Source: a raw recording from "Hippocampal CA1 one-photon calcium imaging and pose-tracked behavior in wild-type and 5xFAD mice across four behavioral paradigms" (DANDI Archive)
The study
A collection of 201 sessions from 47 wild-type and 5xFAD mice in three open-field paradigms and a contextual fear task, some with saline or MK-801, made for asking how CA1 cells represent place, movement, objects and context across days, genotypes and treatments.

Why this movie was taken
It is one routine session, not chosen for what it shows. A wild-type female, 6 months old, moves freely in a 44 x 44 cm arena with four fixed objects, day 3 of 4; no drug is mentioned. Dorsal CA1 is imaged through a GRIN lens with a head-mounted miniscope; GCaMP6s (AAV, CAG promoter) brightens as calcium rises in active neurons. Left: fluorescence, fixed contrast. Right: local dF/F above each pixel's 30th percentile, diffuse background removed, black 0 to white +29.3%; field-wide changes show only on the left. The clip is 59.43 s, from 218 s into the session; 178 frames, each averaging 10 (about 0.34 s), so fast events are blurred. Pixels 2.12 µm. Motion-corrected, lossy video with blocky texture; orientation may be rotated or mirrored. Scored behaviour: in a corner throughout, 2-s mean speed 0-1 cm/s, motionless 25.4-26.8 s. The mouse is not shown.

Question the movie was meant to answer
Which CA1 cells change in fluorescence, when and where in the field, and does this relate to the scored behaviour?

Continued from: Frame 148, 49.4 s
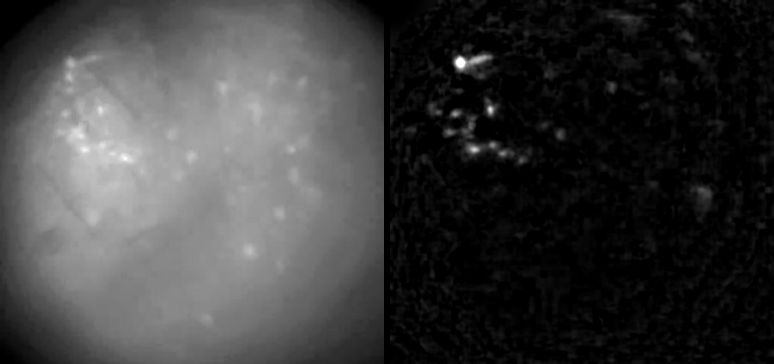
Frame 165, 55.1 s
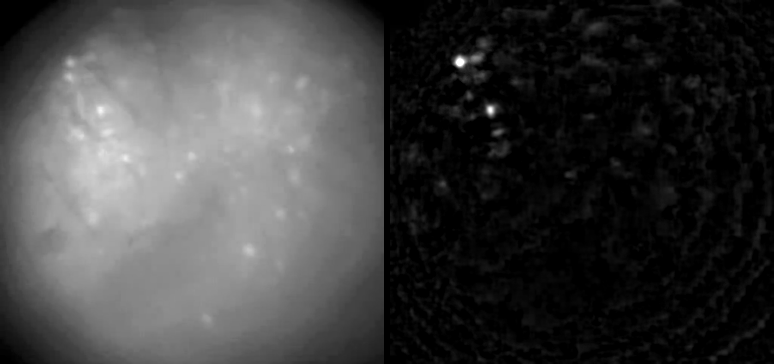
CA1 firing moves through brief, scattered recruitments while one outer-edge cell decays slowly. Through 52.4 s the denser cluster's near-edge row fades, as calcium clearance predicts. By 50.4 s a rim signal and a hazy patch beyond the row switch on, together with the isolated central cell. That cell was bright at the start of the clip, faded to baseline, and now fires again, more weakly; these signals then fade over several seconds. By 52.4 s an inter-cluster cell and weaker spots toward the opposite cluster follow, as does a diffuse patch within the denser cluster. Such scattered onsets could come from repeated shared input or from independent firing; the diffuse patches may be neuropil or out-of-focus cells.

The outer-edge cell remains near the dF/F ceiling, but in raw fluorescence it has lost over 40% of its peak contrast by 54.0 s, then rebounds at 54.4 s. Most signals here halve in one to three seconds, so slow clearance plus at least one renewed burst fits better than steady strong firing. Its elongated neighbour fades, then also rebrightens around 54.1 s. The inner cell nearly reaches baseline before brightening sharply at 55.1 s, also in raw fluorescence and at the same position, so this is probably a new burst.

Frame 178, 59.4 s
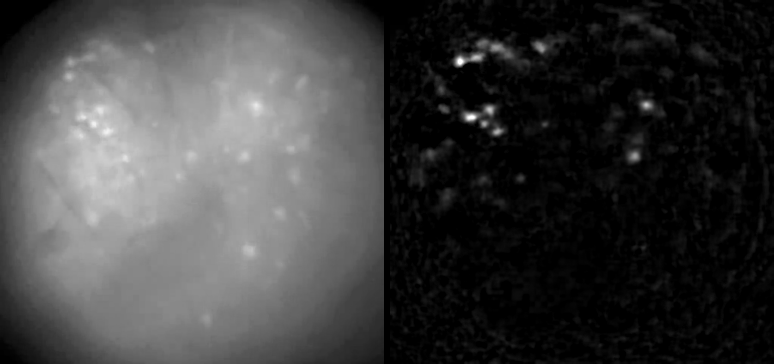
CA1 activity builds from two long-lasting cells into a knot of neighbours, then reaches the opposite cluster as the clip ends. The inner cell of the denser cluster stays bright through 57.1 s, so its new burst probably continued. The elongated outer-edge signal strengthens by 56.4 s, again probably from renewed firing.

By 58.1 s, as the inner cell weakens, a touching neighbour and a cell near the rim switch on. By 58.8 s the knot contains four distinct spots, also clear in raw fluorescence, so several cells have probably joined in sequence. Between 58.8 and 59.4 s, two compact cells of the opposite cluster brighten in both views while the knot holds or dims, arguing against a uniform focus shift; one of them is the cell that was very bright at 35.6 s. Extended or repeated shared drive is plausible; ripples remain untested.

The outer-edge cell ends the clip still bright, with a little under half of the raw contrast it had at 47 s. It has declined gradually throughout, apart from small rebounds, which fits slow calcium clearance topped up by occasional firing. With the mouse still cornered and slow, neither position nor scored movement readily explains this turnover.

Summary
In dorsal CA1, spiking lets calcium into neurons, and GCaMP6s turns bursts into brightening that outlasts them by a second or more. With the mouse nearly still in a corner, small, changing subsets of probable pyramidal cells fired while most of the field stayed near baseline. The denser cluster dominated, and the opposite cluster joined intermittently. Many cells returned: one near-edge cell peaked near 12, 26, 39.6 and 43.6 s, and a rim cell between the clusters fired near 32, 37, 44, 50 and 58 s.

Separated cells switched on close together around 7.1-7.7, 20.8-21.5, 25.5-26.2, 29.5-30.2, 31.9-32.6, 35.2-35.9 and 43.3-44.3 s. Shared input is plausible, but not shown: once nearby spots are counted as one source, these onsets are at most marginally more clustered than when each cell's timing is shuffled. Between these events, local groups took turns: a strong focus from 8.4 s, near-edge cells at 11-14 s, one reactivated cell at 17.5-20.5 s, a rim-side group at 33.2-34.2 s, and a knot of neighbours at 58.1-59.4 s. Most signals then lost half their height in about one to three seconds (median 2.0 s), as calcium clearance predicts. Two cells were much slower: the central cell, halving in about 9 s after the start, and an outer-edge cell, which peaked at 46.7-47.0 s. Whole-field brightness fluctuated by a few percent and rim bands followed it. Steady cells moved by less than about a micrometre, so tissue shift does not explain the main changes.

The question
Partly answered. The movie clearly shows which compact sources changed, when and where: mainly the denser cluster, and the opposite cluster at, for example, 7.7, 17.1, 35.6, 41.3 and 59.4 s. The central cell decayed from the first frame to near baseline by about 27 s and fired again at 50.0 s. The frames at 0.0, 10.4, 26.5, 42.0 and 59.4 s show how far the active set changed. Cell type, and how many cells make up merged or hazy signals, remain unresolved.

The link to behaviour is not answered. Position and speed hardly varied. The 25.5-26.2 s event fell within the single motionless bout, but similar events occurred outside it. Neither changing place nor locomotion readily explains the turnover. Unscored movements or arousal could contribute: in other work, some CA1 place cells keep encoding location during immobility and raise their firing at behavioural state transitions [PMC13400744].

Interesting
1. Neighbouring cells often rose in sequence over about a second or more (5.4-6.4, 11-14, 58.1-59.4 s). This could reflect local shared drive, ripple clusters, or independent firing blurred by scattered light. I am moderately sure of the staggering, unsure of the cause. Test: faster source-extracted imaging with simultaneous CA1 field recording, compared with time-shuffled activity.

2. The outer-edge cell stayed bright from 45 s to the end, but only because its decay was slow: its raw contrast took about nine seconds to halve, with small rebounds, against two to five seconds in other bright cells measured the same way. It may keep firing at a falling rate, clear calcium slowly, or be an interneuron. I am confident of the slow decay, not of the cause. Test: its decay after isolated transients across the session and other corners, and cell-type labelling.

3. Several isolated cells away from the clusters stayed bright and nearly constant in raw fluorescence but dark in dF/F. They may be silent cells with high indicator expression, steadily active cells, or unhealthy cells. I am confident of the pattern, not the cause. Test: follow them during running and across days, then check cell type and nuclear GCaMP filling by histology.

